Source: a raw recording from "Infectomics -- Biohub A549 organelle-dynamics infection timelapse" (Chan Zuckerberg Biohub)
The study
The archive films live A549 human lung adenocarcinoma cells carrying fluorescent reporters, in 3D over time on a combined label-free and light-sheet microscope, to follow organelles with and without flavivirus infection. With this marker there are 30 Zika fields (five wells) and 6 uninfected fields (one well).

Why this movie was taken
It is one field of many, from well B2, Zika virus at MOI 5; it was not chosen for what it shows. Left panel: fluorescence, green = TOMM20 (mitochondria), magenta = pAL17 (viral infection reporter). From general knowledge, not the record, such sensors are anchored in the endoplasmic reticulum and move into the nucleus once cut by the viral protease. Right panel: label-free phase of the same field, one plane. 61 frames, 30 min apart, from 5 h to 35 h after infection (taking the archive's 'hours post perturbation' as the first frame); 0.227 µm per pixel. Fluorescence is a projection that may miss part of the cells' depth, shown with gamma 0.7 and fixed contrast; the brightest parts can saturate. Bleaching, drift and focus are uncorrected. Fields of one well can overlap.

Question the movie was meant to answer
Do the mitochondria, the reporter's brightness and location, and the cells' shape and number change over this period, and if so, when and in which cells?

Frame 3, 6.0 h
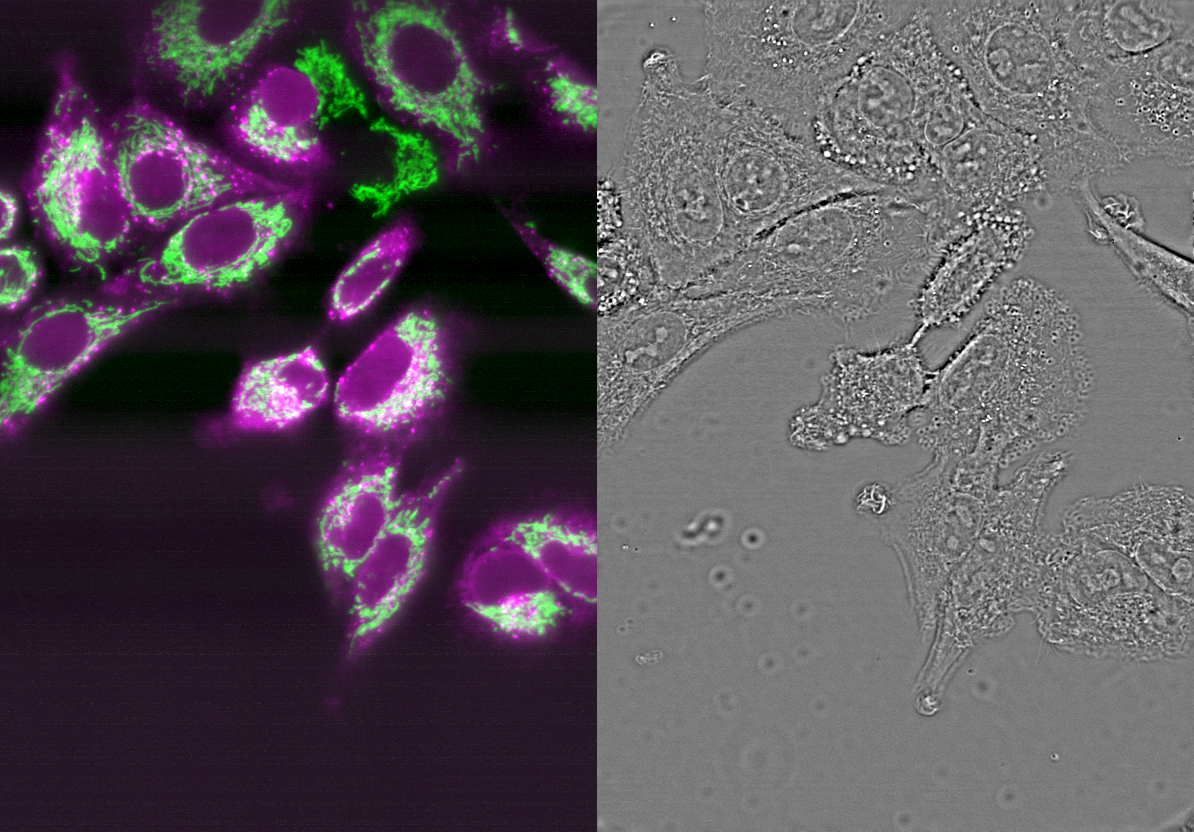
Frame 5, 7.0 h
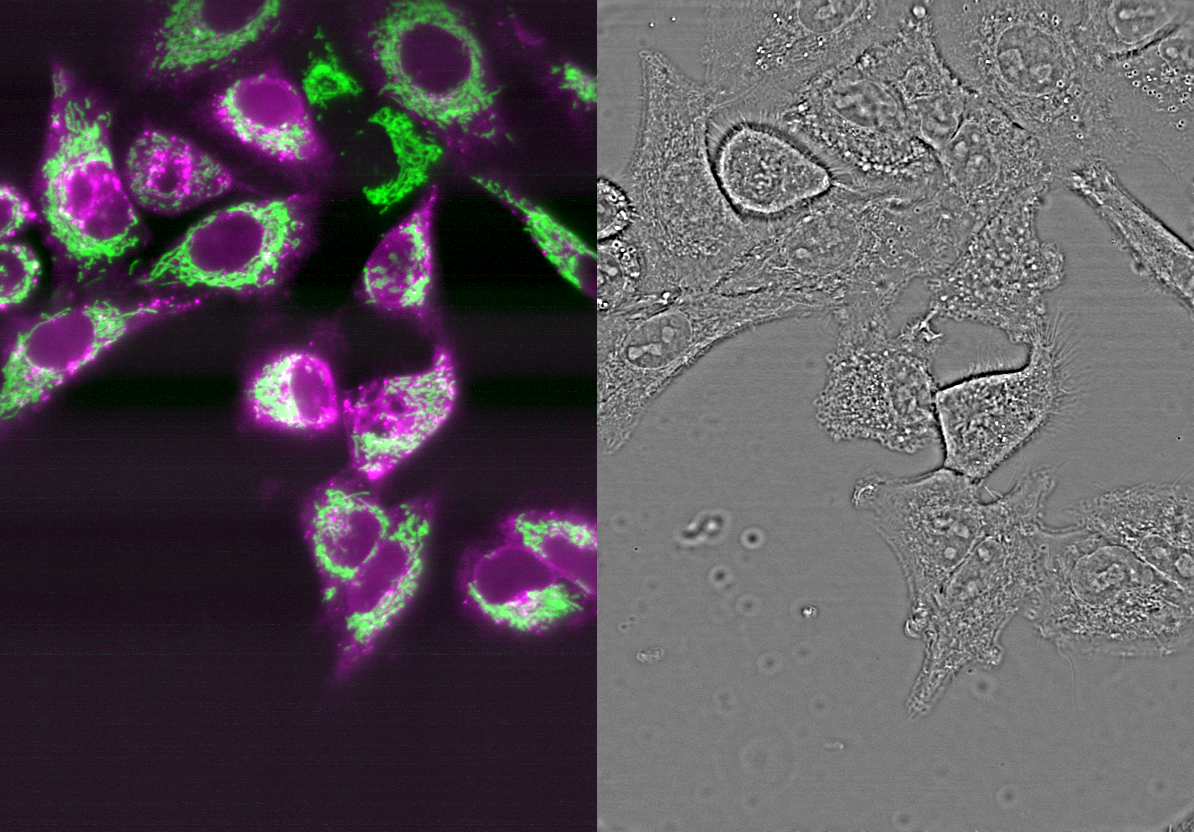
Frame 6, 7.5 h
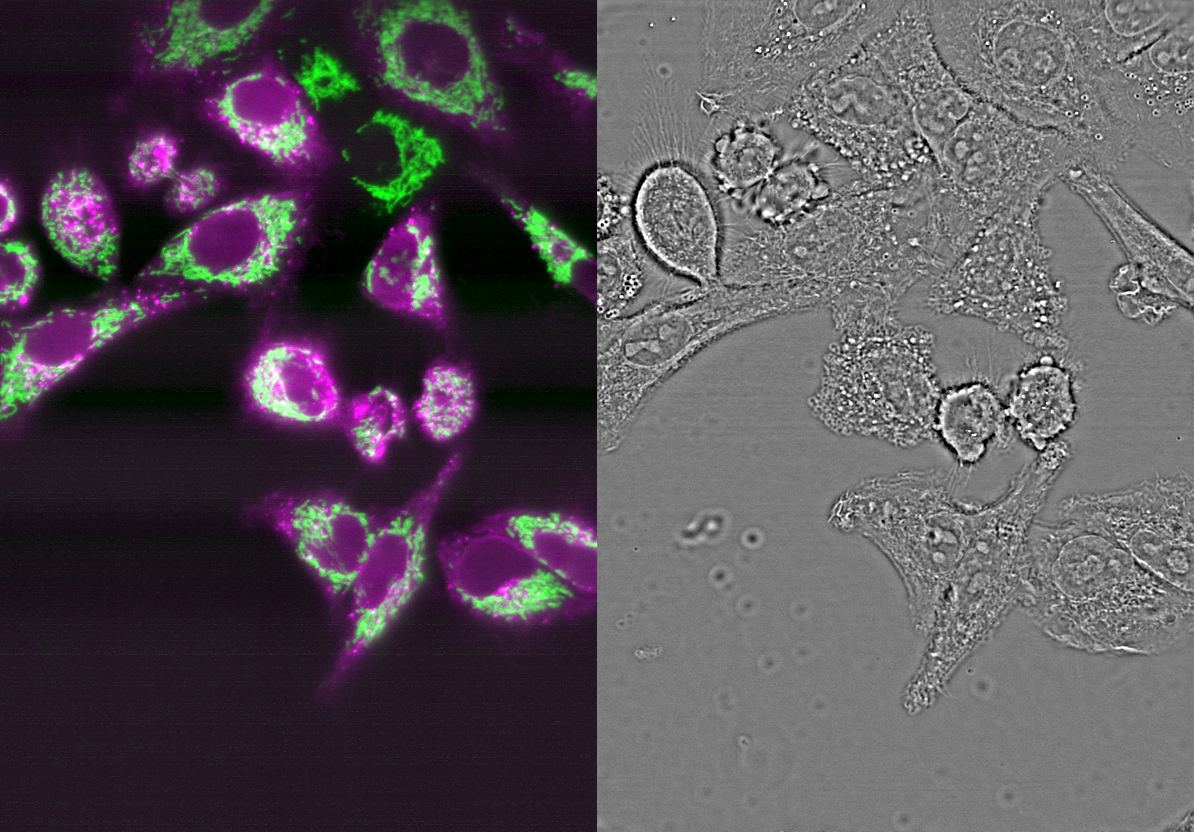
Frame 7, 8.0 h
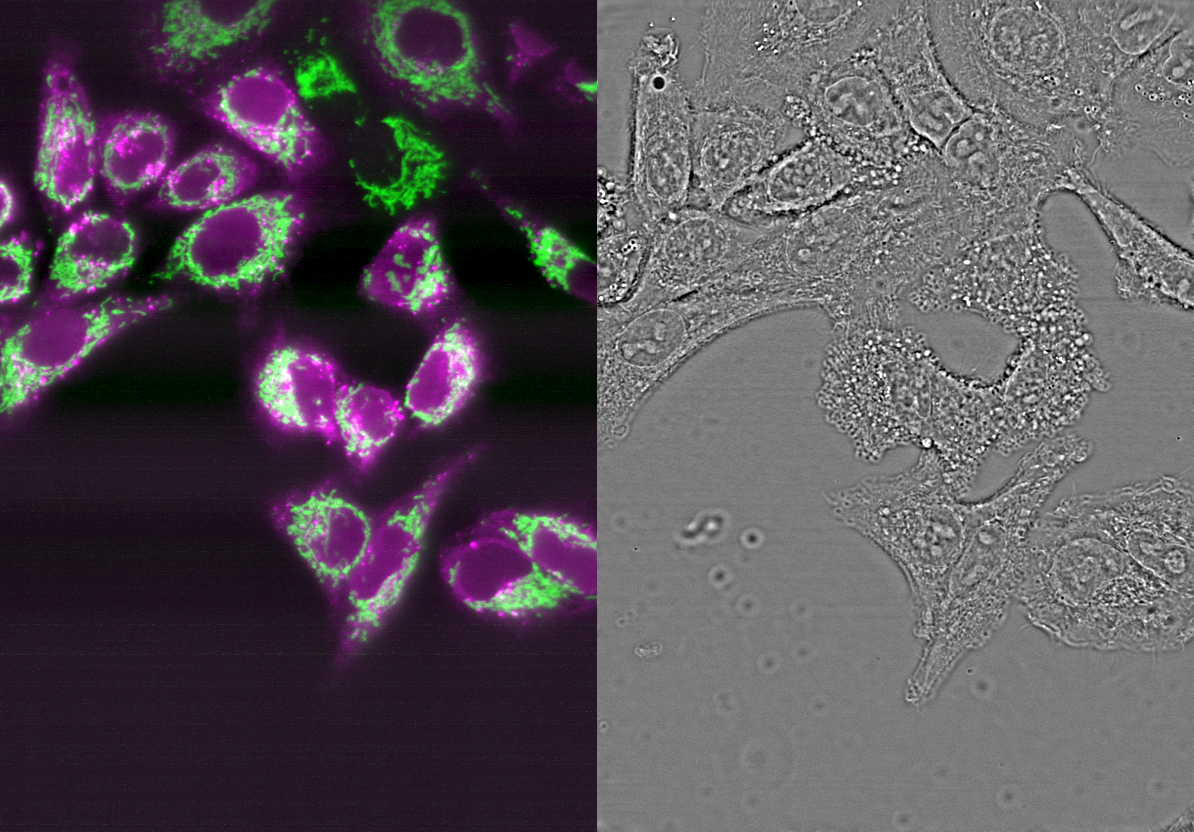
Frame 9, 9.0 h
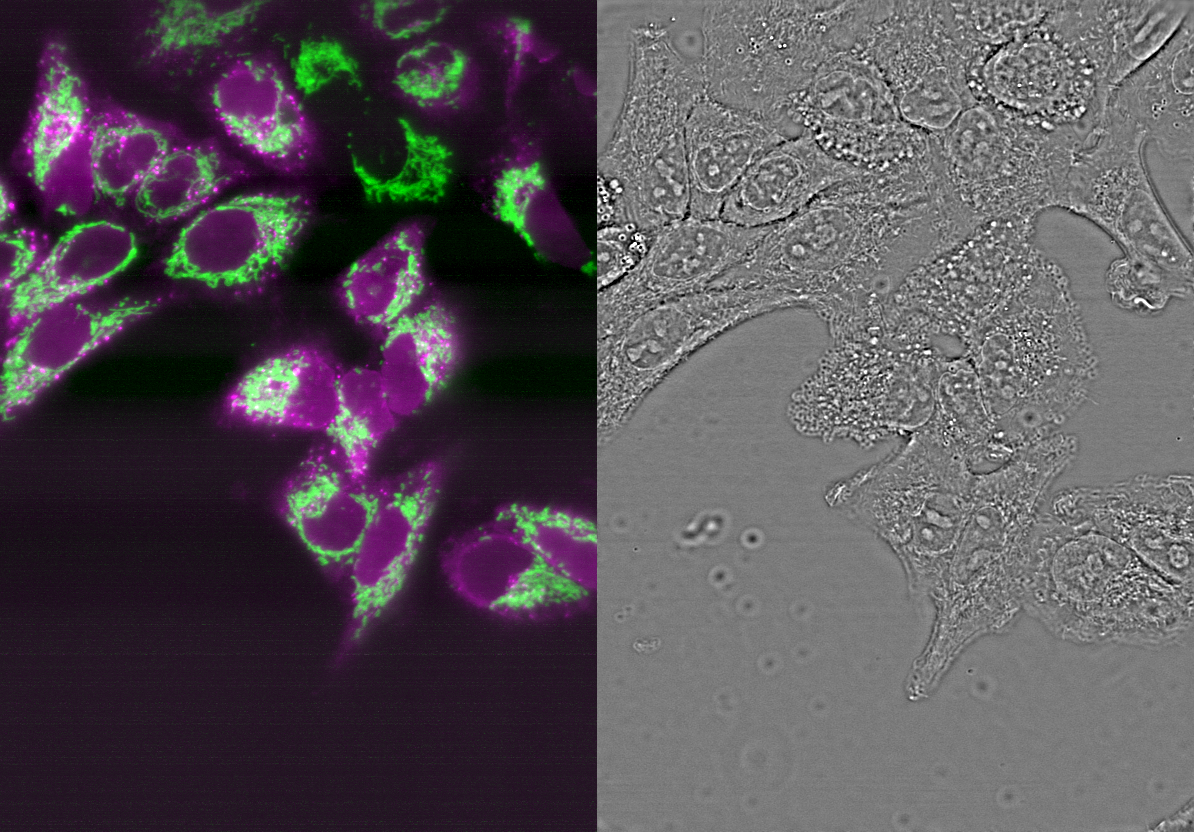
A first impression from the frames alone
Sister cells tend to share reporter timing and die about 2.5 h apart. Left central and uppermost central come from one division. Both moved probe into the nucleus during the first wave, and they died by about 27 h and 29.5 h. The close sheet pair, also sisters, activated together and died by about 27 h and 29.5 h. Both lower-right daughters were late responders (about 22.5 h and 25-27 h), and both slim daughters activated early and survived. Lineage may therefore set the infection clock, for example through viral genomes or host state present in the mother before mitosis. Right central (late) and the small trio cell (never by 35 h) are sisters that differ, so inheritance is not strict. Sisters also stay adjacent, so local exposure or killing by a dying neighbour could give the same pattern.

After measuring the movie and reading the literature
Sister cells share infection timing, not death timing
In four Zika-infected fields, all ten pairs of sister cells we could follow fell together into an early or a late group for the infection signal, but chance and shared neighbourhood are not ruled out, and sisters did not die closer together in time than unrelated cells.

The reader proposed that sister cells share an infection clock and die about 2.5 h apart. The test that matters most, sisters against equally near non-sisters, is inconclusive: 21 possible re-pairings in the main movie, p 0.05 to 0.19 depending on threshold. It was not run elsewhere, and viral RNA was not imaged.

Onset. I tracked 15 nuclei from hand seeds and measured the nuclear to perinuclear reporter ratio. Of six sister pairs, including A/B, which the reader did not list, five switched within 2 h of each other at threshold 1.0 (four at 1.2 or 1.5). The sixth, T/R, differs by at least 7.5 h. The median gap is 0.75 h, against 4.0 h for all non-sisters and 2.0 h for near ones. Much of the likeness among early cells is one shared wave.

The better evidence is early or late class. In four fields, 10 of 10 pairs agree: five early, five late or never. Late pairs have early cells nearby; T, for example, is 15 um from L. But this split was made after seeing the data, pairs were not chosen blind, never-switching pairs may be uninfected, and exact timing differs in T/R and A_4 X/Y and is censored in two pairs. A_4 X3/Z counts as close only after setting aside an early crossing I judged to be neighbour light; by the fixed rule the gap is 8 h.

Death. The reader's times are right to within 0.5 h, but sister gaps of 3.0 and 2.5 h match the non-sister median of 3.0 h, and 4 of 19 non-sister gaps are 0 to 0.5 h. P1 died with C and P2 with U. B died at 24.0 h while its sister A was intact at 27.5 h. In A_4, X3 and sister Z died 7.5 h apart, whereas Z and unrelated X died 0.5 h apart. On the other side, whether a cell dies at all by 35 h agrees in 5 of 5 resolvable main pairs, so some shared fate remains possible.

One uninfected field, by eye every 2 h, shows divisions without a wave of bright nuclei or deaths.

Projection and neighbour overlap can move single onset times by an hour or more but are unlikely to make late pairs agree among early cells. Best reading, inferred: daughters share the mother's infection state, expected when cells divide after exposure to virus; the hour of death varies separately. The record has no analysis. PMC6299096 shows sister correlation in death under cisplatin; only agreement in flavivirus onset class would be new, and I did not find it in titles and abstracts.

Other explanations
1) One shared wave plus local exposure (about 40%): for it, distance-matched p 0.05-0.19, near non-sisters differ by only 1.5-3 h (median, by threshold), P2/A (10 um) by 1.0 h and B/C (13 um) by 0.5 h; against it, late pairs lie among early cells. 2) Inherited reporter level or out-of-focus light raising both ratios (about 10%): sisters share brightness and the ratio was not calibrated; against, the ratio rises severalfold in switching cells and stays flat in T, Q1 and X. 3) Never-switching pairs are simply uninfected: cannot be excluded for I, Q1, X or T; this is still shared status but needs no infection clock. 4) Deaths from a dying neighbour: Z and unrelated X in A_4 died 0.5 h apart, one case; P2 and U died together 75 um apart, so a common window suffices. 5) Bleaching, drift, focus: mean magenta falls, but ratios differ between cells in one frame; unlikely.

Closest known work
PMC6299096 (passages opened) is nearest: HCT116 cells under cisplatin; sister apoptosis times correlate (rho about 0.64, 93 pairs) and unrelated cells at like distance are not as similar in fate. Same: sisters against a distance control. Differs: drug not virus; here onset class agrees and death time does not, in far fewer pairs. Left as new: only the sister agreement in flavivirus reporter onset class. Abstracts only: PMC6039982 (A549 pedigrees under yessotoxin, lineage correlations); PMC5676043 (HSV-1, geminin and RFX7 levels predict viral gene expression); PMC5671993 (HSV-1 onset varies by more than 3 h); PMC5850402 and PMC9640912 (live flavivirus reporters, no sister comparison in abstract). No paper found with this comparison (titles and abstracts only).

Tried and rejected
Sister death synchrony as lineage evidence: not supported. Strict clock: contradicted by T/R and X/Y. Distance-matched permutation: inconclusive, main movie only; not run in other movies, where too few non-sisters were tracked. Not run: blind tracking of the other fields; not possible: viral RNA. S1/S2 ratios after about 25 h discarded (denominator near zero). Z's crossing at 8.5 h, just after birth, set aside after the fact as neighbour signal; the later rise is about 14.5 h. Pairs born after onset (B_3, frames 15-16 and 25) excluded as trivially alike. BL, BR, C, R1, R2 and N1 have unknown earlier lineage, so some 'non-sisters' may be related. Projection mixes light above and below nuclei and neighbours overlap: it can shift a crossing by an hour or more (Z shows this) but is unlikely to turn a 10-h difference into agreement. Sampling at 30 min limits gaps of 0-0.5 h; pairs and fields were selected by visibility. Tracks hand-seeded, overlays inspected.

